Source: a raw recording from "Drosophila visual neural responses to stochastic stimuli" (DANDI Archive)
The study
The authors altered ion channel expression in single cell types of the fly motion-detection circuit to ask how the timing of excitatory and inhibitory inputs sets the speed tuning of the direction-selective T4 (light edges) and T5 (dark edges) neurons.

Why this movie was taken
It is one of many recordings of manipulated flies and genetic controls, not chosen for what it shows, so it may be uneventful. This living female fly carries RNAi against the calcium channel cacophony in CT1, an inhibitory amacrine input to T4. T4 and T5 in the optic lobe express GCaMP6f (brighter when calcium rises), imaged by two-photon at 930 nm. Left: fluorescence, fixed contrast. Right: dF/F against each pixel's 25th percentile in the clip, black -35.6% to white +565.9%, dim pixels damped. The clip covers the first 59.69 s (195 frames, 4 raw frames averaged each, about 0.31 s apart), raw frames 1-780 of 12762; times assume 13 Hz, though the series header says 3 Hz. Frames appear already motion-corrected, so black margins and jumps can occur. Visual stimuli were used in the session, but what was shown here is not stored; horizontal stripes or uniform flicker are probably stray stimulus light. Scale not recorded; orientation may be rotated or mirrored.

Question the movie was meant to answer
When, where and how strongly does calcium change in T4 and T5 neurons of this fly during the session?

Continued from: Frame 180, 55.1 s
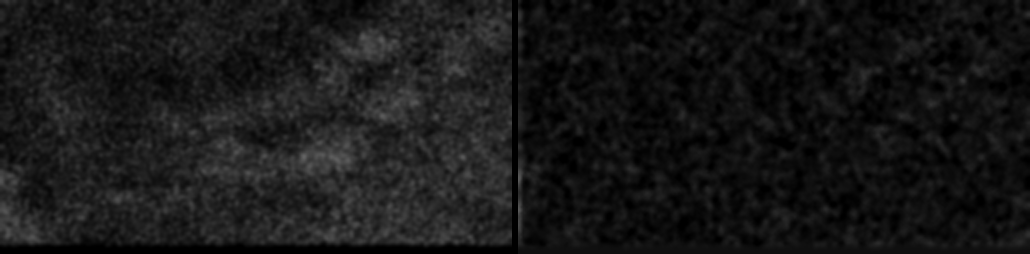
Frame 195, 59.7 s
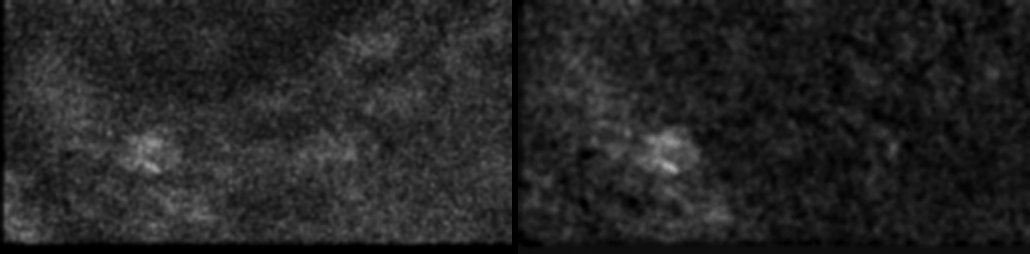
A third strong calcium response has begun in the T4/T5 population, probably T4 cells meeting another light edge. Background light rises evenly from about 57.2 s, and all groups stay at rest through 59.1 s. At 59.4 s a patch of flank neurites rises to about 100% above the background. By 59.7 s a compact cluster farther along reaches roughly 200-250% dF/F, with a short slanted streak near 400%, probably a terminal or small bundle. A weaker oblique band leads into it and fainter strands lie beyond.

The place and order repeat the first response, whose flank patch came at 10.8 s and whose cluster followed at 11.1 s. The second strong response ran the other way, so the stimulus probably alternates direction, with a light and then a dark edge in each cycle of about 24 s. A small brain shift opens the black margin, but the mid-field resting patches stay in place, only fainter.

The clip ends before the peak, and CT1's contribution remains untested.

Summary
T4 and T5 neurons combine delayed and undelayed inputs so that excitation and release from inhibition coincide for preferred motion. GCaMP6f reports the resulting calcium in their neurites. An even background, most likely stray screen light, rises and falls in a cycle of about 24 s, and calcium responses come only while it is changing:

- 10.5-14.5 s, brightening: a strong response started at the flank and swept to the mid-field resting patch, passing the dF/F ceiling from 11.4 to 13.2 s.
- 23.7-24.9 s, dimming: a weak signal, at most about 100% above background, followed the same band in the same direction.
- 33.8-36.0 s, brightening: a strong response swept the opposite way through a separate band, near 400-550%.
- 46.8-47.4 s, dimming: a weak signal followed that second band in its direction.
- From 59.4 s, brightening: the first response began to repeat.

Light edges exciting T4 and dark edges exciting T5, with direction alternating each cycle, are the likeliest cause. Small brain shifts occurred, but neurites outside the active sites moved far less than the activity did.

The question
Largely answered for the first 59.7 s. Calcium rose strongly at 10.8-13.8 s and 33.8-35.7 s, weakly near 24 and 47 s, and again from 59.4 s. Frames at 12.0 and 35.1 s show the strong responses, 13.8 s the decline, 24.0 and 47.1 s the weak ones and 0.0 s rest. Peaks reached 400-550%, exceeding 566% in the first response, so its true maximum is hidden. Stray light alone adds about 40% to dF/F everywhere during bright phases. The two strong responses shared about 1% of their active area, so each place responded to one presumed direction only. T4 and T5 are separated only by inference from edge polarity, and lobula plate layers are not identified. Without the stimulus record, speed tuning cannot be measured, and the effect of CT1 knockdown cannot be judged from one fly.

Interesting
1. Opposite sweeps used adjacent, nearly separate bands, and each weak dimming response kept to the band of the preceding strong one. This is what direction-selective layers shared by T4 and T5 would give. A control fly shows comparable alternating sweeps at similar times, so confidence is fairly high. The stimulus log and a layer marker would settle it.

2. Responses to dimming were several times weaker than to brightening. CT1 makes more synapses on T5 than on T4 (PMC6338461), but losing inhibition would not obviously weaken T5. The dark-edge response was stronger in the control fly examined, though plane and fly differ, so confidence is low. Matched planes in many flies would test it.

3. Trailing columns often lost more than half their signal in 0.3 s, somewhat faster than GCaMP6f at heavily driven motor terminals (half-decay 0.43 s, PMC4846379). A control fly shows the same pace, so brief calcium entry is likelier than tissue sliding. The clock matters too: at 3 Hz all times would be over four times longer. Verified frame times would settle this.

